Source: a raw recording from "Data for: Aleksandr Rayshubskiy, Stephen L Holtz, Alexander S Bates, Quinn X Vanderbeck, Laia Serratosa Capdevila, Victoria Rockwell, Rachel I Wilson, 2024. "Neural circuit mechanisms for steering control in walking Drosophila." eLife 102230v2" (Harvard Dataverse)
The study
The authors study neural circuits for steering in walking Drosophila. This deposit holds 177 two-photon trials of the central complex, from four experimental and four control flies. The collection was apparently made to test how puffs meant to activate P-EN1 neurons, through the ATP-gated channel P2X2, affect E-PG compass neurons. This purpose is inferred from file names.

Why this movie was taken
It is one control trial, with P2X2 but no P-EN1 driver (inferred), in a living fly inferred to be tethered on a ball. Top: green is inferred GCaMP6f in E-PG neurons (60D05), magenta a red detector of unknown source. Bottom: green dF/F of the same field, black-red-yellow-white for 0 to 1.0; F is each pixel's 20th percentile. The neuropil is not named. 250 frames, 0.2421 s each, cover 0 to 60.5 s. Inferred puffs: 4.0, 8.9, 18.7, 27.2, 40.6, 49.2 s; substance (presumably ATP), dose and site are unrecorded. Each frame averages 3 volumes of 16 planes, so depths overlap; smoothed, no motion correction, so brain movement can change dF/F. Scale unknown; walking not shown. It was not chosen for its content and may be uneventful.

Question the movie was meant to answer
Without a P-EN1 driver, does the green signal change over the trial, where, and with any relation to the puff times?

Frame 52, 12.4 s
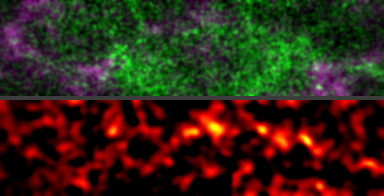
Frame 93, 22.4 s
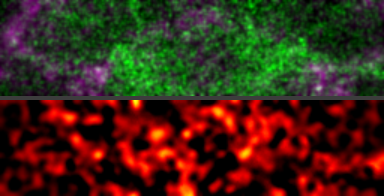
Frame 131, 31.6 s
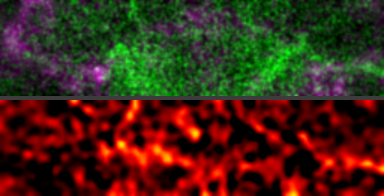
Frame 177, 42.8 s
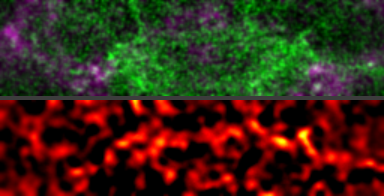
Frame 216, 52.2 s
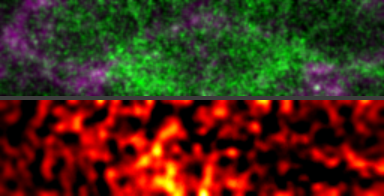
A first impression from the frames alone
Base calcium episodes recur almost periodically, about every 5 s, with one missed slot occupied by the opposite lobe. From the notes, base episodes start near 5.1, 9.5, 14.3, 19.7, 23.1, 27.7, 38.4, 43.2, 48.8, about 53 and 57.8 s. Apart from one long gap, the intervals are roughly 3.4-5.6 s. That long gap (27.7 to 38.4 s) is about twice the usual interval, and the opposite lobe is active in the middle of it (32.3-35.0 s). A heading bump in a freely turning fly need not be this regular. Inference: a steadily circling bump is one option, but the patches drift in both directions (toward the opposite lobe at 20-21 and 23.6-24.5 s, away from it at 27.7-29.6 and 57.8-59.3 s), which argues against constant one-way rotation. Repeated back-and-forth turns, a slow behavioural rhythm, or a slow intrinsic modulation of E-PG activity remain. The interval is also about three times the roughly 1.6 s movement flicker, so depth movement sampled by the plane stack must be excluded. Eleven events in one trial are few.

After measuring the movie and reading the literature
Compass-neuron patch lights up about every five seconds
In one recording of one fly, a patch of the brain's compass cells brightened 11 times in a minute, mostly 3.4 to 5.6 seconds apart, but brain movement is partly linked to it, five other recordings showed weaker rhythms or none, and the fly's turning, the likeliest cause, is not recorded here.

What is missing comes first: ball yaw, plane-resolved volumes and other fly 01 trials were not available, so cause and repeatability in this fly are untested. One check also came out against a clean reading. Brain movement is partly coherent with the signal near 0.21 Hz, even in the red channel, and lagged motion explains 30-42% of the patch variance against about 20% expected from shifted motion.

The first reader's timing is right. In raw green intensity, a patch at the lower edge of the neuropil brightens 11 times in a minute; 9 of 10 intervals are 3.4-5.6 s and one is 10.4 s. In the long gap the left lobe peaks at 34.1 s, on the fitted beat. That detail is weak: there is one such gap, it holds a second flash, the left lobe is active elsewhere, and chance placement is about one in six.

The recurrence is fairly regular, not proven clock-like. Autocorrelation peaks return to 24 s and appear in both halves. Moderately irregular and dead-time simulations rarely matched it (p<=0.024), but a CV 0.25 process did in 11-13% of runs. None of five other movies matched it in the most active patch (0.07-0.23 versus 0.60), yet component analysis found weaker rhythm, mostly at 7-8 s, in 3 of 5. It is the strongest case of six movies, selected afterwards.

Could processing have made it? The 20th-percentile dF/F did not, since raw green shows it. Averaging three volumes should strongly suppress faster signals near 4.1 Hz that could alias to 0.2 Hz (inference). The projection cannot exclude depth movement. Against movement as the whole cause: the change is confined to one green patch, red there is little rhythmic, registration changes nothing, and motion regression removes no more rhythm than shifted motion does. The link may instead reflect the fly moving as the compass signal moves.

Biologically, the patch is best read as the heading bump visiting one ring sector. Of 12 events, 5 drift left, 2 right and 5 hardly move, which argues against steady circling. Repeated turns or waxing in place remain. Puffs preceded 4 of 11 onsets within 1.2 s; the phase test was negative.

The source says the control bump often moves spontaneously, and turning moves it in darkness (PMC5440168). Only the near-regular interval in one trial is left as new; my searches were limited. A matching yaw rhythm would make it ordinary.

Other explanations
Probabilities are exclusive and, with the best explanation, sum to 100%.
1. Ordinary irregular bump visits that look regular in a selected trial: 23%. For: CV 0.25 renewal not excluded; weaker rhythms at other periods in other movies. Against: CV 0.37 and dead-time nulls p<=0.024; both halves regular.
2. Brain or depth movement, alone or shaping the patch: 8%. For: coherence and lagged regression above shift nulls; 3 x 1.6 s = 4.8 s, and in-plane motion has an autocorrelation maximum at 4.96 s. Against: change confined to one green patch, red there little rhythmic, registration no effect, no 1:3 lock, motion regression removes no more rhythm than shifted motion. Depth motion is not measurable in a projection.
3. Intrinsic E-PG amplitude rhythm without turning: 8%. For: 5 of 12 events nearly stationary. Not testable without ball data.
4. Steady one-way circling: 5%. For: regular interval, part of the ring hidden. Against: drift both ways (5 left, 2 right of 12); only weak lagged correlation of base and left lobe (0.19 at about 1 s).
5. Puff-driven: 4%. For: 4 of 6 puffs came 0.5-1.1 s before an onset (p=0.046). Against: 7 of 11 onsets had no puff in the preceding 1.2 s; phase test p=0.43.

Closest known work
Nearest opened: PMC12279373 (passages): same dataset; says the bump often moves spontaneously in controls; gives no regularity. PMC5440168 (opened, passages): E-PG bump follows the turning fly in darkness and can move either way, enough to make such patches; no 5 s rhythm in passages read. PMC10881393 (opened, passages): E-PG heading and goal-directed walking; no periodic bump in passages read. Left as new: only the near-regular interval in one trial. Abstract only: PMC13724273 (slow-wave half-center oscillation in fan-shaped-body sleep neurons; other cells, sleep), PMC4205811 (saccadic turns in walking flies; no calcium), PMC6279864 (more turning in sugar search; no calcium).

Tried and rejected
Registration artefact; 1:3 lock to the 1.6 s flicker; red-channel bleed; puff locking by phase (a looser latency test gave p=0.046); strict alternation of left lobe and base (r=-0.06). Not rejected: a link between slow brain movement and the patch. I had set the coherence of a check aside as resting on few segments; tested against circular shifts it stands in part. Also against a clean story: the upper arch correlates negatively with the base (-0.27), and the process at the right edge positively (0.33 raw, 0.23 registered, p=0.033).

